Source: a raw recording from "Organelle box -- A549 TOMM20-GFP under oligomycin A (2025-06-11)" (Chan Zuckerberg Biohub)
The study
Live, uninfected A549 human lung adenocarcinoma cells, endogenously GFP-tagged at TOMM20 (mitochondrial outer membrane), were given oligomycin A (0.5 or 5 uM), which blocks mitochondrial ATP synthase, or the vehicle DMSO, 3 h or 21 h before the first frame.

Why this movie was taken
It is one of nine fields of well 06 (5 uM oligomycin A, 3 h before the first frame), part of a collection comparing dose and time of treatment with vehicle; it was not chosen for what it shows. Top left: TOMM20-GFP. Top right: brightfield, one plane. Bottom left: nuclear stain. Bottom right: merge, GFP green and nuclear stain magenta. Only 3 frames, at 3, 4 and 5 h after treatment; 0.349 µm per pixel. Spinning-disk confocal; GFP is a maximum projection that may not span the whole cell depth. Fluorescence is reduced in size, with gamma 0.7 and fixed contrast; the brightest parts can saturate. Bleaching, drift and focus are uncorrected. Cells can move, divide or detach unseen between frames. There is no untreated frame; vehicle cells are in other movies. Fields of one well may overlap and are not independent replicates.

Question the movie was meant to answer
Do the mitochondrial marker, nuclei and cell shape change between 3 and 5 h after 5 uM oligomycin A, and if so how?

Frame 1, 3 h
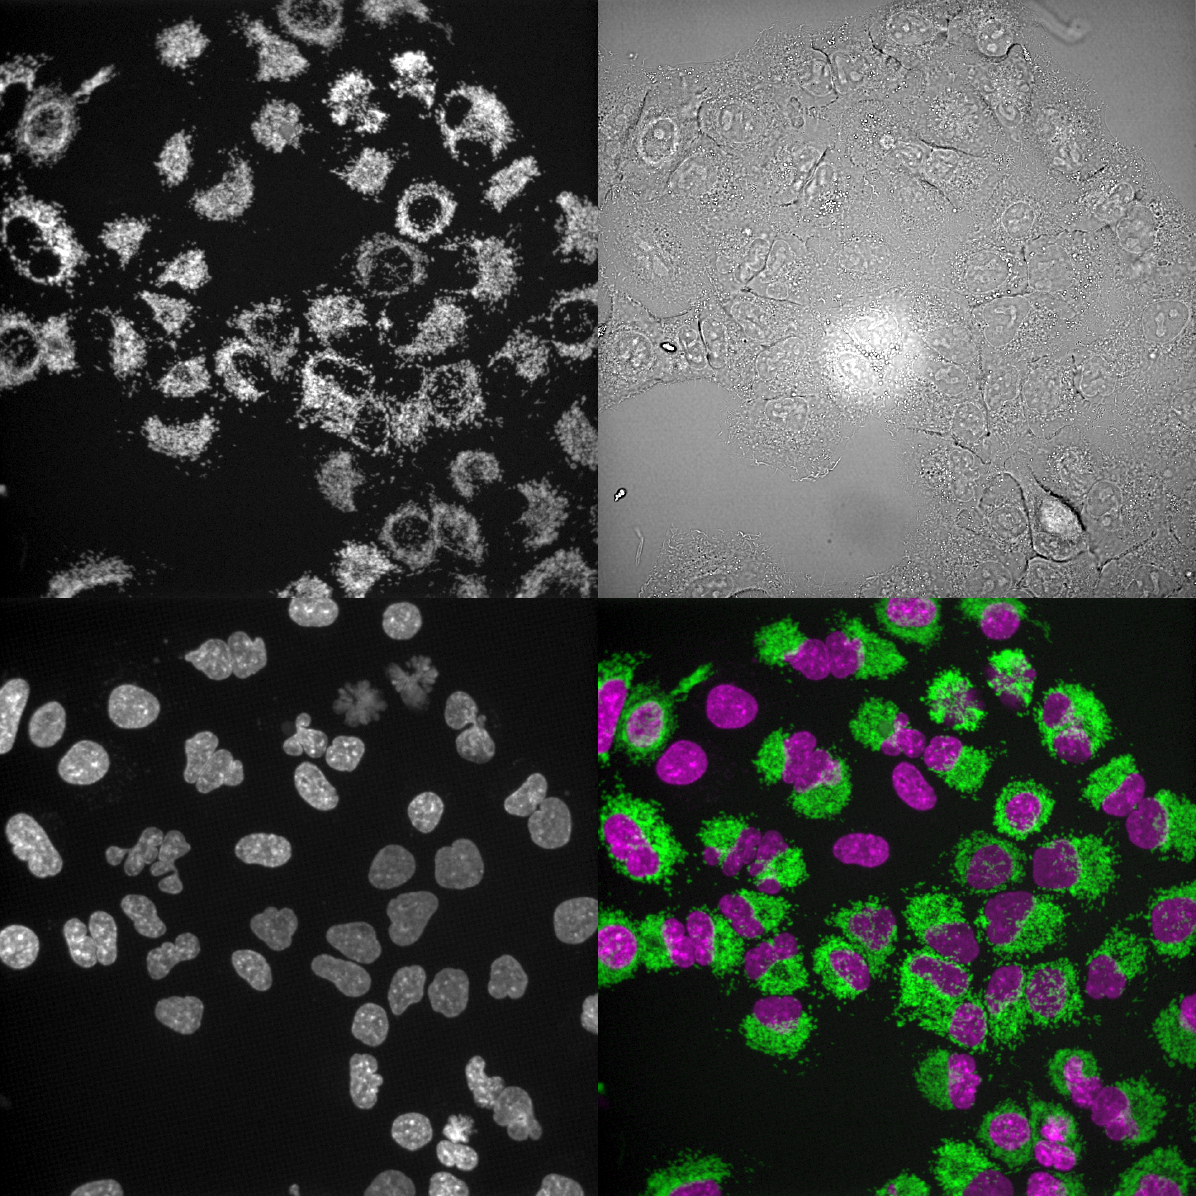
These A549 cells carry GFP on TOMM20, a receptor of the outer-membrane complex that imports proteins into mitochondria. It shows where mitochondria lie and how they are shaped, but not their membrane potential or ATP output. Normally, protons flowing back through ATP synthase drive ATP production while fusion and fission remodel the network. Oligomycin blocks that flow, which slows respiration and usually raises the membrane potential (as in neuroblastoma cells, PMC7914502), so cells must lean on glycolysis. In other cells, such stress can cause fragmentation through AMPK-driven fission or OMA1 cleavage of the fusion protein OPA1.

Three hours into treatment, most mitochondria are short rods and dots. They gather around the nucleus or in a crescent on one side, with isolated pieces reaching into thin cytoplasm. In vehicle fields of the same age many are tubules, with connected pieces nearly twice as long, so the drug has probably fragmented the network, although each condition is one well. A few intact nuclei lack appreciable GFP, probably non-expressing cells.

The cells remain mostly flat and attached. Many nuclei are lobed, as some are in vehicle, and several sit in closely facing pairs, some with a cell border already between them, that may be recent daughters. Two cells have rosette-like chromatin among mitochondria, suggesting prometaphase, yet they have not rounded up as mitotic cells usually do. A third clump of chromatin lies against a bilobed nucleus in one refractile body, so it may be a mitotic cell lying over a neighbour or a single abnormal cell.

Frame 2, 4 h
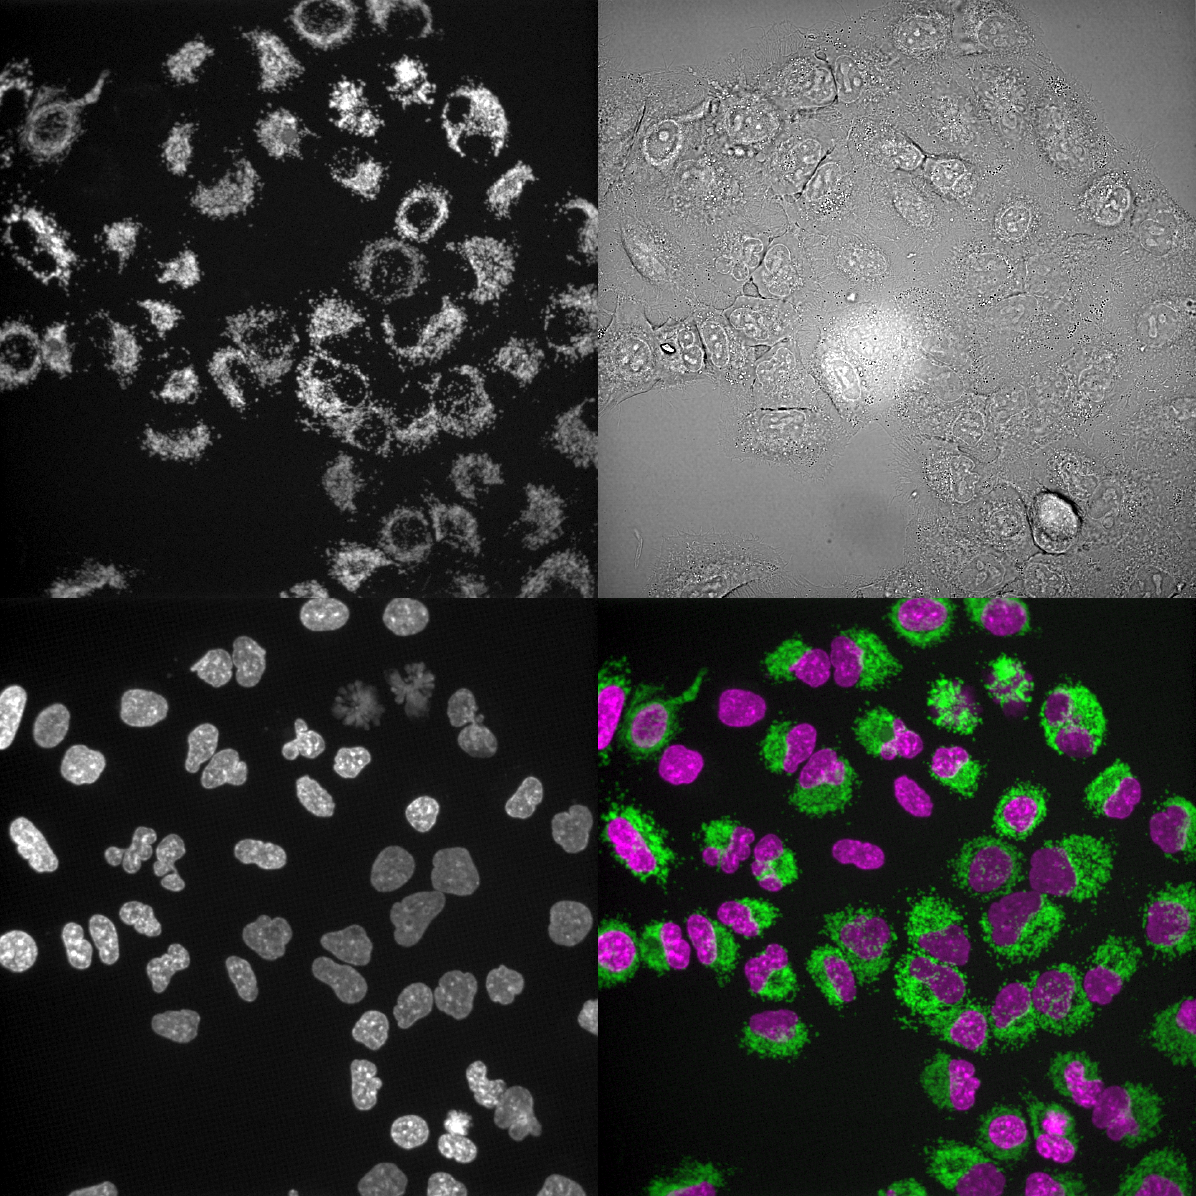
The two cells with rosette-like chromatin have not divided: an hour later they hold the same kind of chromosome cluster, still flat, among mitochondria that now form coarser clumps. Mitosis usually takes under an hour, so they are probably delayed. Limited ATP for spindle motors could contribute, but light alone prolongs mitosis in other human cells (PMC10620154), and stain or pre-existing spindle defects remain possible. The refractile body with the third chromatin clump becomes rounder and more sharply edged, fitting either mitotic rounding or early detachment.

The first signs of contraction appear. Tracked nuclei lose about a tenth of their area, which vehicle nuclei barely do, and one cell lacking GFP has pushed out a row of small blebs. Several closely apposed nuclei have moved apart, by up to about 7 µm between their edges. This fits daughters separating, but cells drawing back from a shared contact as they shrink would look the same. Their nuclei stay lobed.

Mitochondria remain short and punctate, with no return to a network. In several cells they draw into tighter crescents beside the nucleus. Total GFP falls by about a quarter and the area it covers by about a fifth, but vehicle cells lose as much, so bleaching probably explains most of that. Most cells stay attached.

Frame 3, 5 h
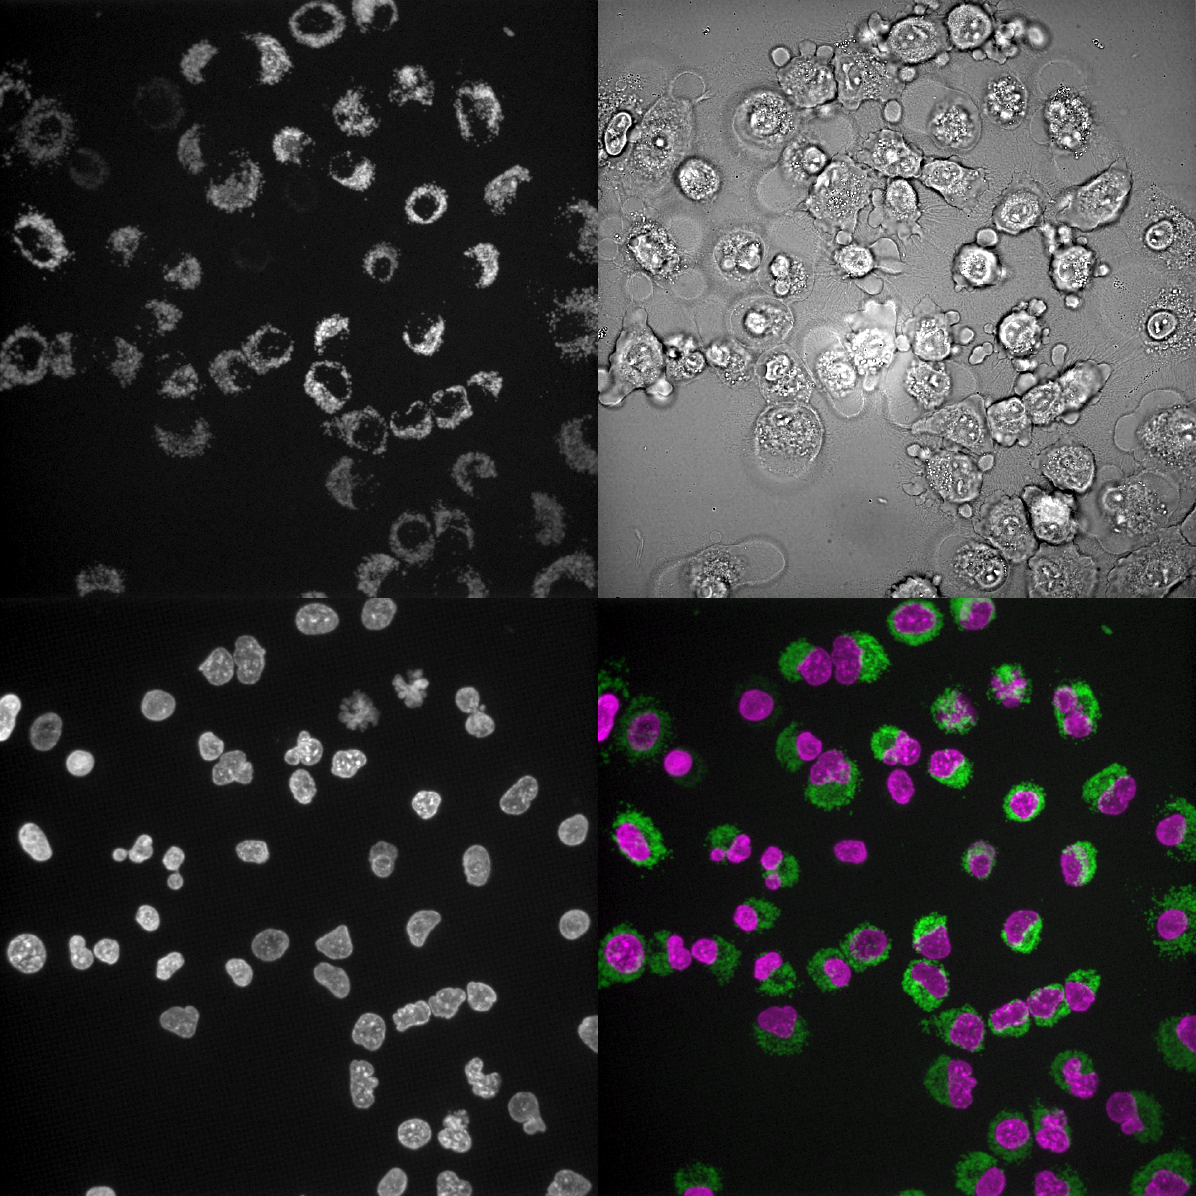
The A549 population has gone into crisis: within this hour most flat cells have contracted, lost their broad contacts and pushed out blebs, many of them large, clear balloons. Such balloons form where membrane detaches from the actomyosin cortex and fluid enters. Failing ATP would favour this by weakening cortical attachment and ion pumping, as in oncosis (PMC3513597), but ATP is not reported here. Vehicle cells at the same time also contract in part, so imaging stress probably contributes and the drug appears to worsen it.

Nuclei lose about a third of their area, to a median near 107 µm², and become smoother; several lobed ones now look like rounded pieces. Vehicle nuclei shrink by only 11 to 17%. Widespread apoptotic fragmentation is not evident, so these cells may be dying by a mixed or necrotic route; no death marker confirms it.

In many cells mitochondria collapse into compact perinuclear caps and rings, following the retracting cytoplasm. In two neighbouring cells they stay scattered, but these are not spared: their nuclei halve in area and turn sharply outlined while the cell edge becomes hard to find. TOMM20-GFP halves in this hour against roughly a third lost in vehicle, so bleaching explains much but perhaps not all. The two prometaphase-like cells still have not divided, although they too now balloon, and the third chromatin clump is looser and dimmer.

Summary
ATP synthase normally uses the mitochondrial proton gradient to make ATP; with oligomycin blocking it, cells depend on glycolysis. TOMM20-GFP reports where the outer membrane lies and its shape, not how well mitochondria make ATP. At 3 h the A549 cells were flat and attached, with mitochondria already short and punctate, unlike the tubules of vehicle cells, and mostly gathered beside or around nuclei. At 4 h most cells were still spread, but nuclei had shrunk by about a tenth, one cell was blebbing, some closely paired nuclei had moved apart, and mitochondria had drawn closer to the nucleus in several cells. Between 4 and 5 h most cells contracted, lost contacts and formed blebs and clear balloons. Mitochondria packed into compact caps and rings in many cells, GFP halved, and nuclei lost about a third of their area. Energy failure weakening the cortex and ion pumping could explain this, but respiration and ATP were not measured, and vehicle cells contract too, less severely. Two prometaphase-like cells remained undivided throughout. Whether the blebbing cells were dying or could recover is unknown.

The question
Yes, all three change, mainly between the 4 and 5 h frames. Mitochondria start punctate at 3 h and stay so; what changes is their distribution, from scattered or loosely perinuclear to compact in many cells, with weaker GFP. Up to 4 h that dimming matches vehicle, so it is probably mostly bleaching; afterwards it is greater than in vehicle. Tracked nuclei go from a median of about 175 to 154 to 107 µm². Cell shape shifts most, from flat to contracted and blebbing. Other fields help with cause. Punctate mitochondria at 3 h set both 5 µM fields checked apart from two vehicle fields, so the drug probably fragments the network, although vehicle tubules also shorten during imaging. About 70 to 75% of tracked nuclei lose over a fifth of their area in the last hour in those drug fields, against about 40% in vehicle, 20% after 21 h of 5 µM and 10% at 0.5 µM. The crisis is therefore not specific to oligomycin: imaging stress probably triggers it and recent high-dose drug probably worsens it. With one well per condition this is suggestive only.

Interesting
First, cells lacking appreciable TOMM20-GFP also contract at 5 h, and their nuclei shrink, so the crisis probably does not require the tag. I am fairly confident. A faint GFP-channel signal appears around some of them, perhaps autofluorescence or weak signal concentrated by rounding; untagged A549 cells, with and without drug, would test this.

Second, the nuclear stain is about twice as bright in this drug well as in vehicle at 3 h, and vehicle catches up only at 5 h, when its cells begin to contract. Stressed cells may take up or retain more dye, for example through weaker efflux, and more dye could make light more harmful; well-to-well staining differences could also explain it. I am unsure which. Cells imaged once at 5 h, and with no stain, would separate drug from imaging, and an ATP sensor with varied glucose would test energy failure.

Third, two cells hold prometaphase-like chromosomes for two hours without rounding up. Delay is likely, its cause uncertain: another cell in this well stays in metaphase for the same two hours, but a vehicle cell that had rounded up with condensed chromosomes by 4 h is also undivided at 5 h. Low ATP, light, stain or a spindle defect all remain possible. Tubulin and kinetochore imaging, with drug washout and lower light, would help. Lobed nuclei also occur in vehicle, so they need not come from the drug.

